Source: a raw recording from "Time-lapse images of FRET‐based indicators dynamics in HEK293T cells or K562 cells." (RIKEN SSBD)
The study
Clustered protocadherins are cell-surface adhesion proteins involved in neuronal self-recognition. The authors put a FRET donor or acceptor in the protocadherin ectodomain, mix separately transfected live HEK293T cells, and image donor-acceptor cell contacts 24 h later. Original and optimized linkers, and matched and mismatched pairs, are compared.

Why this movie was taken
It is one of several recordings of a matched pair with optimized linkers. Both cells express a mouse γB2 chimera with EC2-EC3 from γA3, without the intracellular domain; one carries mTurquoise2 in EC1, the other Venus in EC5. Top panel, cyan: donor (405 nm excitation). Bottom, yellow: Venus excited directly at 515 nm, not a FRET channel. Both show the same 27.6 x 7.2 µm field in one confocal plane (60x). There are 60 frames, about 1.04 s apart, 0 to 61.3 s. Between frames 10 (9.3 s) and 11 (10.4 s), a brief full-power 515 nm pulse was aimed at an undrawn 2.8 µm circle, about 56% from the left and 40% from the top of each panel. Images are lightly smoothed and enlarged 3x, with fixed contrast per channel and no drift or fading correction. Temperature is unknown.

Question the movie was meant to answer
Does donor signal in the targeted spot change after the acceptor-bleaching pulse, and how does each channel behave there and along the contact over time?

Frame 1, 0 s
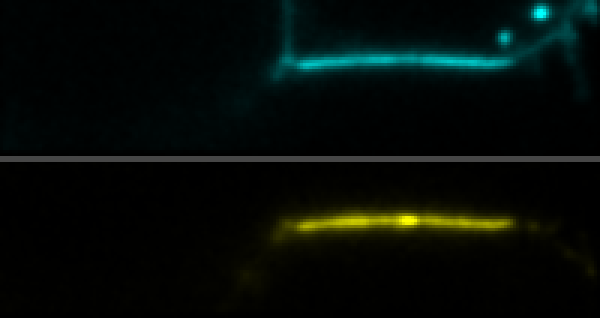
The donor cell above and the acceptor cell below have already built a protocadherin-rich junction about 10 µm long. mTurquoise2 and Venus both concentrate along this shared line and are much fainter on the membranes leading away from it, into the donor cell's side above and the acceptor cell's side below. That fits proteins being trapped where they bind a partner.

In other work, clustered protocadherins pair head-to-tail across the gap through EC1–EC4, and cis dimers link these pairs into lattices. Because both cells carry the same γA3-derived EC2–EC3, their recognition surfaces match. Antiparallel pairing should bring the donor in EC1 near the partner's EC5 Venus, so energy transfer would dim the donor. Destroying Venus locally should then brighten mTurquoise2 there, while any Venus return would report exchange of molecules.

Overlap alone does not prove FRET, since confocal resolution far exceeds the nanometre range of transfer. The junction is also uneven: a Venus-rich cluster lies about 3 µm along the contact from the target centre, outside the circle, without an equally strong donor peak. Two donor-only puncta off the contact are probably vesicles in the donor cell. This is the baseline before the pulse.

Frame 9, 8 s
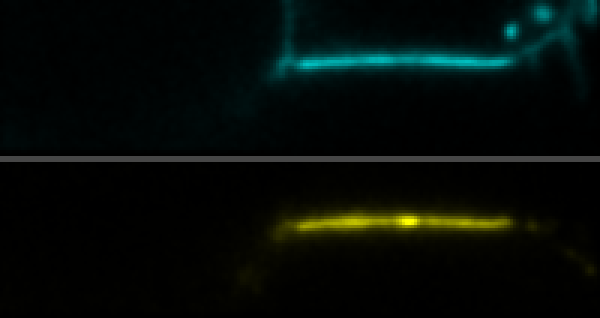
The junction holds its form before the pulse: the two cells keep the same contact length and shape, mTurquoise2 shows no local rise at the future target, and the Venus-rich cluster stays where it was. Venus fades by roughly 5–8% without changing its pattern, probably from imaging. A protein-rich patch that neither spreads nor drifts for 8 s fits protocadherins held in a slowly rearranging assembly. A constant pattern cannot show that individual molecules are immobile, though, because balanced exchange would look the same. The bleach will test that.

The donor cell's puncta, by contrast, are restless. The one nearest the contact shifts by a few tenths of a micrometre. A fainter punctum appears beside it at 4 s and probably runs past it, away from the contact and deeper into the donor cell, leaving view by about 7 s. It covers about 0.9 µm between successive frames, a pace that fits motor transport better than diffusion, though its identity across frames is inferred. The farther punctum dims markedly from about 5 s. This supports their being vesicles, probably carrying mTurquoise2-tagged protocadherin and moving in and out of the focal plane. Neither fusion nor delivery to the junction can be concluded.

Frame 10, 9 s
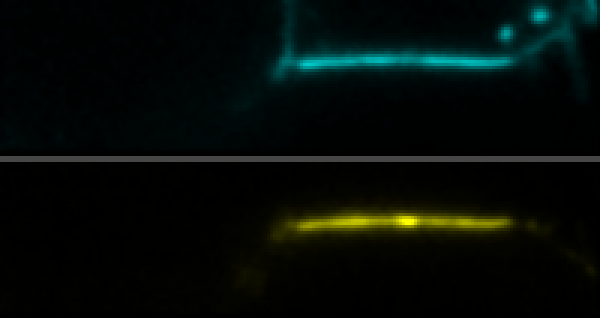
The junction reaches the end of its pre-pulse baseline essentially unchanged. mTurquoise2 and Venus keep the same extent and general pattern along the contact, with no lasting donor change at the target, so a sharp step in the next frame could be credited to the pulse rather than to a trend already under way.

One detail sharpens the first note: at the Venus-rich cluster, mTurquoise2 is not merely without a peak but slightly dimmer than on either side, in both frames. Stronger local quenching by extra acceptor could do this, but so could less donor there, or an acceptor-cell vesicle or membrane fold against the contact.

In the donor cell, the nearer punctum shifts about 0.25 µm and dims slightly, while the farther one brightens again. That recovery fits a vesicle moving in and out of the focal plane better than loss of its cargo. The steady junction beside them argues against whole-field drift.

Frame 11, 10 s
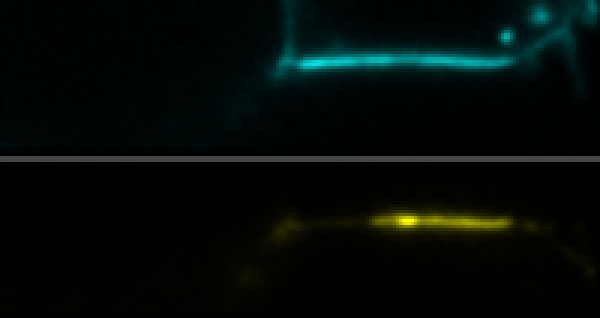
The pulse has destroyed about 90% of the Venus fluorescence across the near third of the junction, roughly 3.5 µm, leaving only a faint trace. The acceptor cell's protocadherins are probably still in place but dark, since the donor line keeps its position and continuity and the contact shows no sign of separating. Venus persists in the rest of the junction, including the bright cluster. The acceptor cell's faint membrane just beyond the contact's near end stays visible but loses about a third of its signal, either from the pulse's fringe or because loosely held molecules there moved through the beam. The boundary facing the cluster is steep, so intact acceptor has not mixed far inward by this first frame, as expected if adhesive assemblies restrain it.

mTurquoise2 survives and brightens by about 15% along the bleached stretch. The gain peaks near 20% close to the target's centre, dwindles to a few per cent at the boundary facing the cluster, and is absent from the unbleached remainder. That fits release from FRET quenching, and therefore EC1 lying close to partner EC5. The step is modest, however. A Venus photoproduct could contribute, and so could direct brightening of the donor by the pulse, which raised CFP by 10–15% without any acceptor in other work [PMC3072413]. Later frames must show whether it persists and stays confined to the target.

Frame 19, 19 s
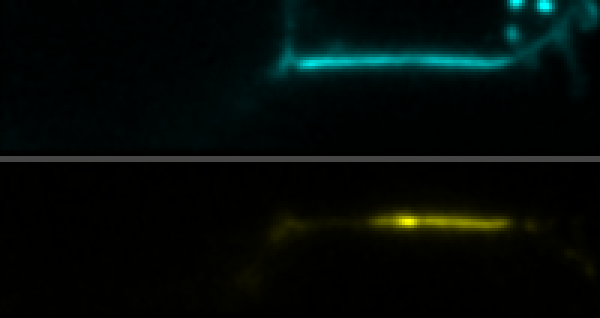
The junction keeps its bleached gap for about 9 s after the pulse, so fresh acceptor is not visibly replacing the darkened protocadherins. Venus stays very weak in the targeted stretch, and the boundary facing the bright cluster remains steep and in place. Freely diffusing membrane proteins would typically spread a micrometre or more in this time, so the acceptor molecules are probably held by trans pairing and cis assembly. This chimera lacks its intracellular domain, so any restraint need not come from that domain's links to the cytoskeleton.

mTurquoise2 remains relatively bright along the same stretch, without a clear further rise or decay. A lasting, local donor gain with acceptor still dark fits sustained dequenching and argues against a momentary disturbance, though a stable Venus photoproduct is not excluded.

In the donor cell, the nearer vesicle dims, then partly recovers, and the farther one moves about 0.5 µm away from the contact and brightens. Another bright punctum appears beside it at 19 s; none visibly joins the junction.

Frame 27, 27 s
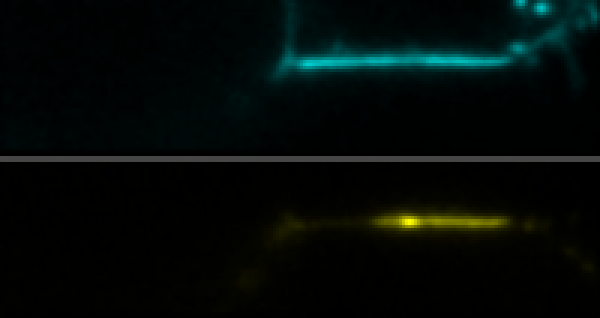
The donor cell sends a vesicle-like carrier, probably holding mTurquoise2-tagged protocadherin, to the junction and along its cytoplasmic side. It can be followed frame by frame from the donor cell's interior, near the puncta by the contact's far end, at 20 s. It approaches at about 1 µm/s, lies just off the membrane at 22 s, then meets the contact and moves another 2.4 µm toward the bleached stretch by 26 s. Its mean speed along the contact is near 0.6 µm/s, slowing at the end. This directed run fits motor transport along microtubules better than diffusion.

The carrier flattens against the junction and is gone by 27 s, more than 2 µm short of the bleached stretch and leaving no lasting donor increase. Fusion with rapid spreading is possible, but so is departure from the focal plane. Its brightening is not FRET release: it travels, stays outside the target, and has no matching Venus change. Meanwhile the vesicle nearest the far end closes in on the membrane there.

Venus in the target remains very weak about 17 s after the pulse, with its boundary barely moved, strengthening the case for slow acceptor exchange. mTurquoise2 there is still about 8% above its pre-pulse level, roughly half the initial step; the unbleached donor is also slightly dimmer by now, so fading probably explains part of that decline.

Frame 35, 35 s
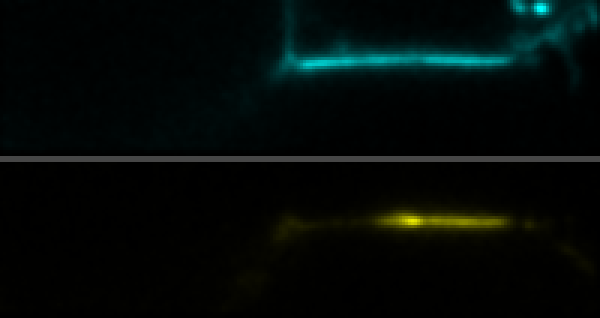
The bleached stretch stays dark about 25 s after the pulse, so the acceptor cell has still not visibly replaced its darkened protocadherins. At a typical membrane-protein diffusion rate (about 0.1 µm²/s), molecules would spread roughly 2 µm in that time, enough to blur a 3 µm gap. Yet the boundary beside the Venus-rich cluster barely moves, which fits molecules held in a trans- and cis-linked lattice. The cluster dims slightly and its peak shifts by only 0.1–0.2 µm, too little to show cargo leaving for the gap.

mTurquoise2 persists along the target without a further step, as expected if dequenching lasts while the acceptor stays dark. Its shallow dip at the cluster also remains.

In the donor cell, the vesicle at the contact's far end blurs by 30 s, sharpens at 32 s and blurs again. It is probably bobbing through the focal plane, so its fading is not evidence of fusion, and no new carrier runs along the junction.

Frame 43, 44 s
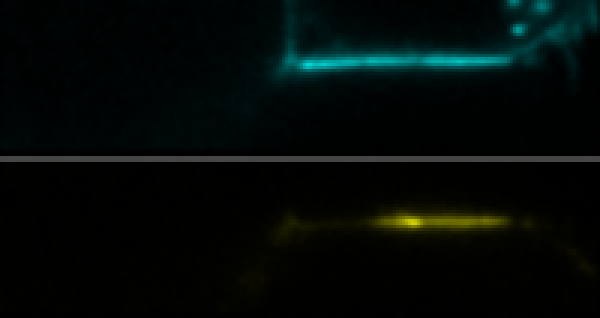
The acceptor cell leaves its bleached stretch dark about 34 s after the pulse, so Venus-tagged protocadherin exchange remains too slow to see. The boundary beside the Venus-rich cluster neither advances nor broadens by more than about 0.2 µm. That limits effective diffusion along the contact to roughly 0.001 µm²/s or less, since 0.01 µm²/s would already have spread molecules about 0.8 µm. Single trans bonds are weak in other work (about 22 µM for the γB2 ectodomain [PMC5106212]), so such slowness fits molecules that must break several contacts before they can move. Surviving Venus has lost about a quarter of its signal since the pulse without filling the gap, which fits fading from imaging better than redistribution.

The donor cell keeps mTurquoise2 relatively bright along the target, about 6% above its pre-pulse level, while the unbleached donor has slipped about 7% below its own. The local gain is therefore still there relative to the rest of the contact, and the dip at the cluster persists.

Near the contact's far end, a donor-cell vesicle comes into focus by 38 s about 1.3 µm off the membrane, inside the donor cell's cytoplasm, and then barely moves for 6 s, unlike the earlier runner. It may be the vesicle that had blurred against the far-end membrane, now lifted away and paused or tethered. The vesicle farther from the contact dims, but nothing visibly delivers protein to the junction.

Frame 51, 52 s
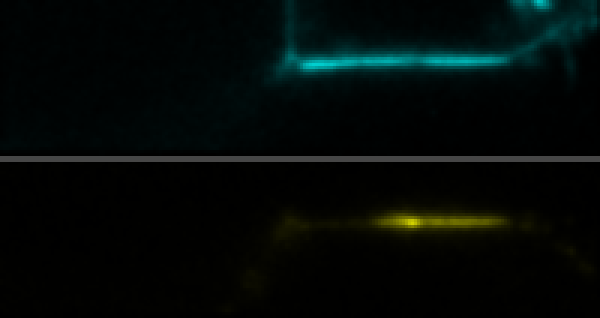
The donor cell moves its probable mTurquoise2-carrying vesicle away from the junction, weakening the case that it was being delivered there. The vesicle waits about 1.3 µm into the cytoplasm from the contact's far end, then jumps about 0.6 µm inward between 45 and 47 s. It holds until 50 s, moves inward again by 51 s and is not separately traceable at 52 s. This stop-and-go retreat fits a carrier pausing between short motor-driven moves, though a brief tether release is possible. A fainter punctum is clear about 0.7 µm from the membrane at 49 s, lies about 0.7 µm farther inward at 50 s, and has faded from view by 51 s, leaving no donor increase on the contact. It too was probably heading into the cell, or leaving the focal plane, rather than delivering protein.

The acceptor cell still does not visibly refill its bleached stretch about 42 s after the pulse. Venus keeps its boundary, and mTurquoise2 shows no sustained change along the target, so the junction remains stable despite active vesicle traffic beside it.

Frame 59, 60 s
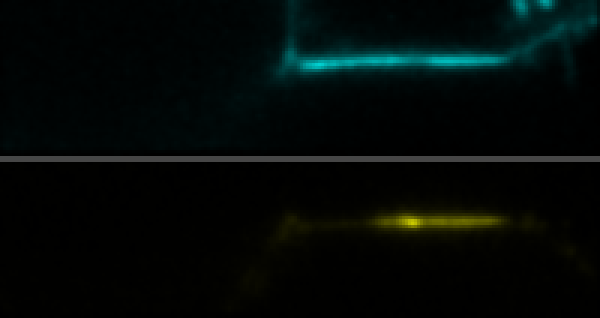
The junction ends the recording with its bleached gap still open about 50 s after the pulse, so the acceptor cell has not visibly exchanged its darkened protocadherins for bright ones. The boundary beside the Venus-rich cluster is no wider than just after the pulse. Surviving Venus has lost about a third of its signal since then, and the acceptor cell's sparse membrane has lost a similar share, so this is imaging fade rather than flow into the gap. The assembly probably turns over in minutes or longer, though the movie cannot separate trans binding from cis crowding.

mTurquoise2 in the target is now only about 5% above its pre-pulse level, but the unbleached part of the contact has fallen about 10% below its own, so the target remains roughly 15% brighter relative to the rest. The dip at the cluster remains. A lasting relative donor gain beside lasting acceptor loss fits FRET in this matched pair, although photoproduct and mismatched-pair controls must set how much of it is energy transfer.

A donor-cell vesicle appears about 1 µm from the junction, near its far end, at 57 s. It shifts about 0.35 µm toward that end and slightly inward by 59 s, then is gone at 60 s. It never meets the contact, so it probably crossed the focal plane rather than delivered protein.

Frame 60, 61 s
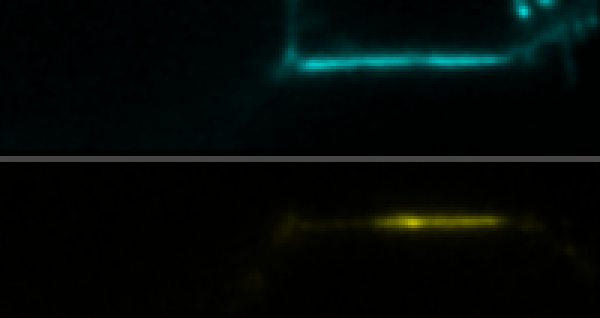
The junction shows no new event in this last second: the acceptor cell's bleached stretch stays dark about 51 s after the pulse, with its edge beside the Venus-rich cluster in place. mTurquoise2 keeps its brightness along the target and its dip near the cluster, with differences no larger than frame-to-frame flicker.

The test has a limit, because only acceptor molecules were marked by bleaching. The lasting gap therefore reports slow exchange in the acceptor cell, while donor mobility remains untested. Donor molecules could still shuffle along the contact, since any that moved opposite dark Venus would also be unquenched. If both sides are locked in one trans-linked lattice, donors are probably slow too, but bleaching mTurquoise2 would be needed to show it.

In the donor cell, the vesicle nearer the contact sharpens and shifts about 0.2 µm toward it without reaching it, consistent with continued vesicle movement beside a stable adhesion.

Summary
The two cells hold each other through matched protocadherins, which concentrate in a 10 µm junction and are sparse on membranes outside it. In other work, such proteins pair head-to-tail across the gap and link sideways into zippers [PMC8901172]; antiparallel pairing should bring donor EC1 near partner EC5. From 0 to 9.3 s the junction keeps its form. The pulse before 10.4 s darkens about 90% of Venus over roughly 3.5 µm at its near end, and mTurquoise2 there brightens by about 15% while the contact stays intact. Through 61.3 s the acceptor cell does not visibly refill the gap, and the bleach edge does not broaden, which limits effective diffusion to roughly 0.001 µm²/s or less. The proteins are probably restrained by many weak trans and cis bonds. This chimera lacks the intracellular domain, and a related isoform without it, γB4, forms ordered arrays between HEK293 cells [PMC11830823]. Surviving Venus loses about a third of its signal, probably from imaging. Vesicles, probably carrying mTurquoise2-tagged protein, keep moving in the donor cell without visibly adding donor to the junction.

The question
Largely answered for this contact, but not how much is FRET. Donor in the target steps up about 15% at 10.4 s as Venus falls, with no step in the unbleached contact; the gain is largest near the target's centre. It then drifts down to about 5% above baseline by 61 s, while the unbleached donor falls about 10%, so the relative gain persists. Venus in the target stays near 10% of its starting level; elsewhere it persists and fades. In companion recordings, two other matched chimera contacts step up about 14% and 21–23%, a matched γB2 contact about 30%, and two mismatched contacts about 3% and 10%. This supports dequenching across the junction, but some of the rise here may be photoproduct or donor brightening by the pulse [PMC3072413]. So few contacts cannot set that share; donor-only cells and donor lifetimes would. Donor mobility is untested.

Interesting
1. The contact seems to shorten slightly while its bleach pattern stays sharp. Between 10 and 61 s the far end retreats about 0.3–0.4 µm in both channels, while the near end and Venus cluster shift about 0.2 µm the opposite way. The bleach edge first follows the cluster, then partly returns. Confidence is low, since cell movement or tilt could contribute. Test: bleach several stripes, track their spacing, and compare cis-interface mutants.

2. The Venus-rich cluster sits beside a persistent mTurquoise2 dip, almost 20% below its flanks. Local acceptor excess could quench donor more strongly, or the donor could be scarce, or an acceptor-cell vesicle or fold could abut the contact. The pattern is fairly certain; the cause is not. Test: bleach the cluster itself, with donor lifetime imaging and super-resolution.

3. A donor-cell carrier came from the cell interior at about 1 µm/s from 20 s, ran about 2.4 µm along the contact at a mean 0.6 µm/s by 26 s, then vanished at 27 s. Other puncta moved away from the contact, at 4–7 s and 45–51 s. This suggests two-way motor transport beneath the junction; confidence is moderate because the motors and the carrier's fate are unseen. Test: use nocodazole, Rab markers and a pH-sensitive tag to detect fusion.

